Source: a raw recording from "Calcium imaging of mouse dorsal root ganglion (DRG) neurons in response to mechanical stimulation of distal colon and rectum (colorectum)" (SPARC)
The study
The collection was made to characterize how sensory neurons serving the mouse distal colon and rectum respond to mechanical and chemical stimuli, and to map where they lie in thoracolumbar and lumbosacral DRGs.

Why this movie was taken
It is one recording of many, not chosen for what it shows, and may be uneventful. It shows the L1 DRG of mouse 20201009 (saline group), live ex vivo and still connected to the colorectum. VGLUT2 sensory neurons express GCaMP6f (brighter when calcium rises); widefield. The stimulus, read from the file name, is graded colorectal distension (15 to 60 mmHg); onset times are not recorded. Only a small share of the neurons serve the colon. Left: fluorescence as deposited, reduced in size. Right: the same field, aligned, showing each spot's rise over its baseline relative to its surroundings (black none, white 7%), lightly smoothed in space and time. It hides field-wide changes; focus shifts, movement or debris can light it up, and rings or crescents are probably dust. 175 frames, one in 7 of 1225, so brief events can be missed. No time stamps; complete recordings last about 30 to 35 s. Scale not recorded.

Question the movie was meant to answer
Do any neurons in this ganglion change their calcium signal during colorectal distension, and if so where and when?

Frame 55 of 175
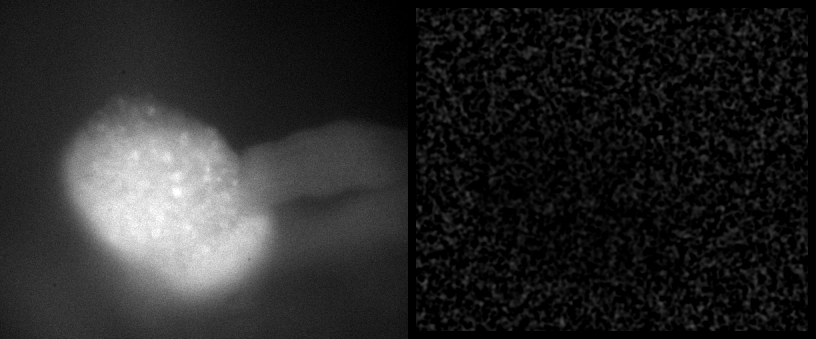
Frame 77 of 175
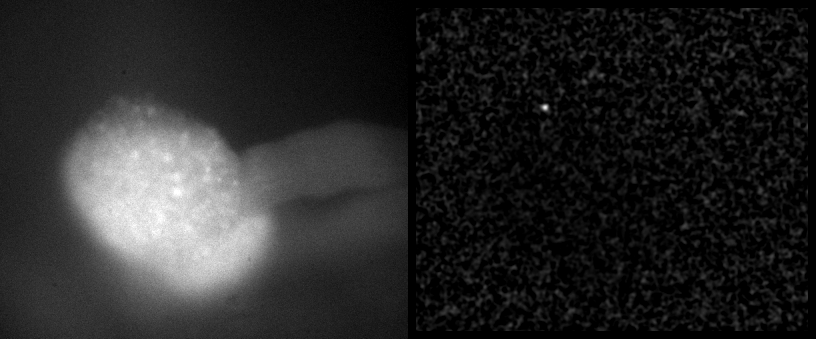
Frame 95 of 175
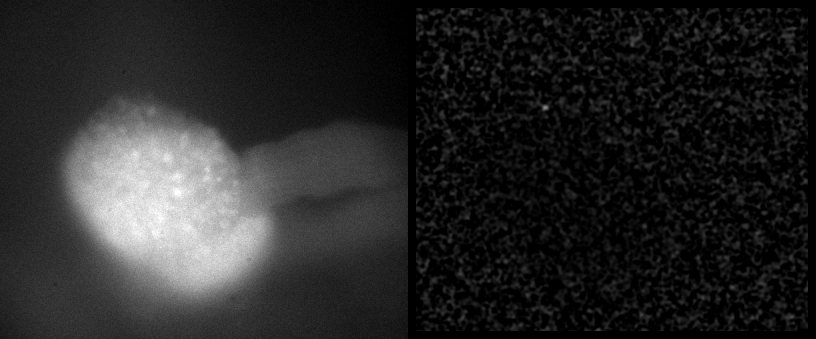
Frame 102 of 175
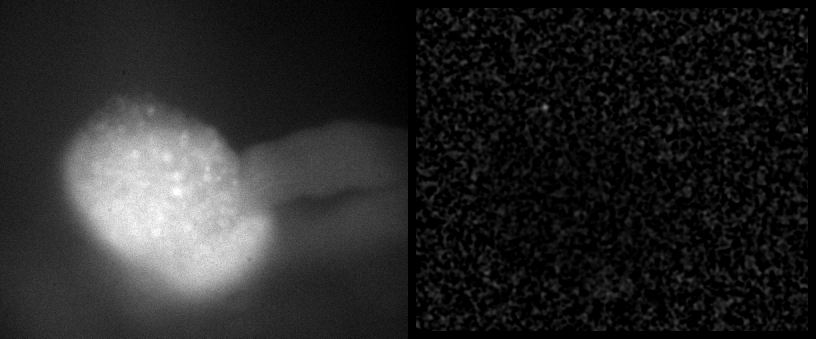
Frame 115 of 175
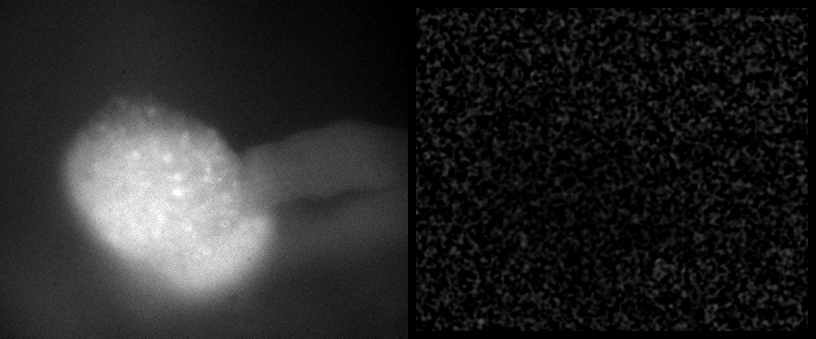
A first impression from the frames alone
One neuron bursts repeatedly, out of step with the presumed distension. Seen: the same small spot rises and falls several times (clear in frames 70, 77-80, 95-105, 129-130, 140-149, 165), with quiet maps between (frames 90, 115, 155-160). It is active in the gap between presumed steps 2 and 3, silent early in the largest step, and strongest about 2 s after the last release. Established: colonic stretch afferents usually fire with wall load and adapt. Inference: the cell is either spontaneously active (perhaps not colonic), or driven by something slower than pressure, such as colonic contractions. The fixed place and slow fades make a real neuron very likely; the cause is open.

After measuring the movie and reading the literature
One sensory neuron fires off the pressure beat
In a mouse sensory ganglion still wired to the bowel, one small cell flashed seven times in a single recording, with five of the seven peaks falling between or after the inferred pressure steps; what triggered it cannot be told from this film.

What could not be tested comes first: there is no pressure log, no view of the colon, no undistended recording and no repeat trial, so the cause of this cell's firing is unknown.

What is seen is firm. One of 40 candidate sites in the movie repeats: a compact, soma-sized spot on the dim upper edge of the L1 ganglion that brightens seven times, by 5 to 20%, at frames 52, 67, 77, 103, 130, 141 and 165. Among 500 sites matched for brightness, the largest peak was 2.9%. The spot holds its place and fades with a constant of about 1.3 s, near the 1-2 s recovery published for this indicator in ganglion cells. The trace comes from the deposited fluorescence, so the filtered panel did not create it, and all seven peaks survive removal of image shift, though smaller.

The pressure steps, only presumed before, can be read from the tissue: the ganglion is pulled in four growing plateaus, about frames 8-31, 40-64, 73-97 and 106-129, matching the published 5-s steps. On this inferred clock the reader's timing holds. The cell is active between steps 2 and 3, silent early in the largest step, and strongest about 2.3 s after the last release. Five of seven peaks lie outside the steps, and pressure does not predict the trace significantly.

Against a simple 'spontaneous' reading stand two facts. None of the peaks falls in the first 10 s (chance 0.09), and three of four releases are followed by a peak within 0-6 frames, a post hoc result at p=0.08. Motion also shares 28% of the variance. I therefore put ongoing, pressure-independent firing at only about 45%, with recruitment of a high-threshold colonic afferent, and a response to release or contraction, at about 25% each. Nothing shows that the cell serves the colon.

One of five other movies, a T12 ganglion of another mouse, has a comparable cell, 3 of 5 peaks outside the steps. Two other L1 distension movies do not, and the Lyr1 movie is the same trial in another plane, where the cell is not detected. A shear movie has multi-peaked cells, under a different stimulus.

The nearest published results are resting discharge in colonic splanchnic nerves and spontaneous ganglion transients. The text read of the source paper does not discuss off-step firing. What remains is a modest caution: in this recording, one cell's transients during a distension run were not simply responses to pressure.

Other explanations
1. High-threshold colonic afferent recruited at 30 mmHg or more, then irregular or after-firing (about 25%). FOR: quiet until step 2; rises at 77 after step 3 onset. AGAINST: only 1 of 4 onsets is followed by a peak; falls to zero by 113-118 of the 60 mmHg step.
2. Response to release, wall relaxation or colonic contraction (about 25%). FOR: 3 of 4 releases followed by a peak (p=0.08, post hoc); no muscle blocker in the listed bath; muscular afferents respond to contraction. AGAINST: first release is not followed; peaks at 52, 77, 141 and 165 are not at a release; no shared timing with spot 183,148 (r=0.14, null 95th percentile 0.32); no measurable ganglion motion at 165 and only settling-sized motion at 141. Colon not filmed.
3. Motion, focus or dust (about 3%). FOR: 28% of variance tracks shift. AGAINST: peaks survive shift regression, two occur in stillness, centroid fixed.
4. Light- or damage-evoked firing (about 2%): activity begins late in illumination; untestable here.

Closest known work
Nearest: PMC10894664 (opened): spontaneous discharge of mouse lumbar splanchnic colonic afferents between distensions, with atropine and nifedipine; multi-unit nerve, not a single soma. PMC11017743 (opened): spontaneous GCaMP6s transients in L4 DRG in vivo, including 7.9% of cells in saline controls; no gut stimulus. PMC6513768 (opened): same lab, L5-S1, evoked responses, 1-2 s decay. PMC7991386 (opened): apparently the same preparation; evoked responses only. PMC3791392 (opened): ongoing calcium transients in colonic afferent endings under maintained stretch, muscle paralysed. PMC6288476 (opened): review; muscular afferents respond to contraction. Left as new: only that one L1 soma in this preparation does this during graded distension.

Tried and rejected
Out-of-focus copy in Lyr1, the simultaneous second plane (motion r=0.95-0.96 at zero lag): best r=0.31 after a search, random 95th percentile 0.24, maximum 0.32; no independent-camera confirmation. Shared drive with 183,148: not significant. Post-release motion as a contraction proxy: two planes disagree, so noise. Errors corrected: my first spot scan masked out the dim margin and split two vertically stacked movies sideways; in a check the L1 20200623 hits lay at the panel border for the same reason. Redone correctly in a check: none there.
Processing: the right panel's filtering could not have made this, because the trace is from the left panel; keeping 1 frame in 7 cannot invent events lasting many kept frames, but peak times are good to about 0.2 s and briefer events may be missed. Downsizing and 8-bit depth blur soma size; the percentages include out-of-focus light and are not calibrated dF/F.

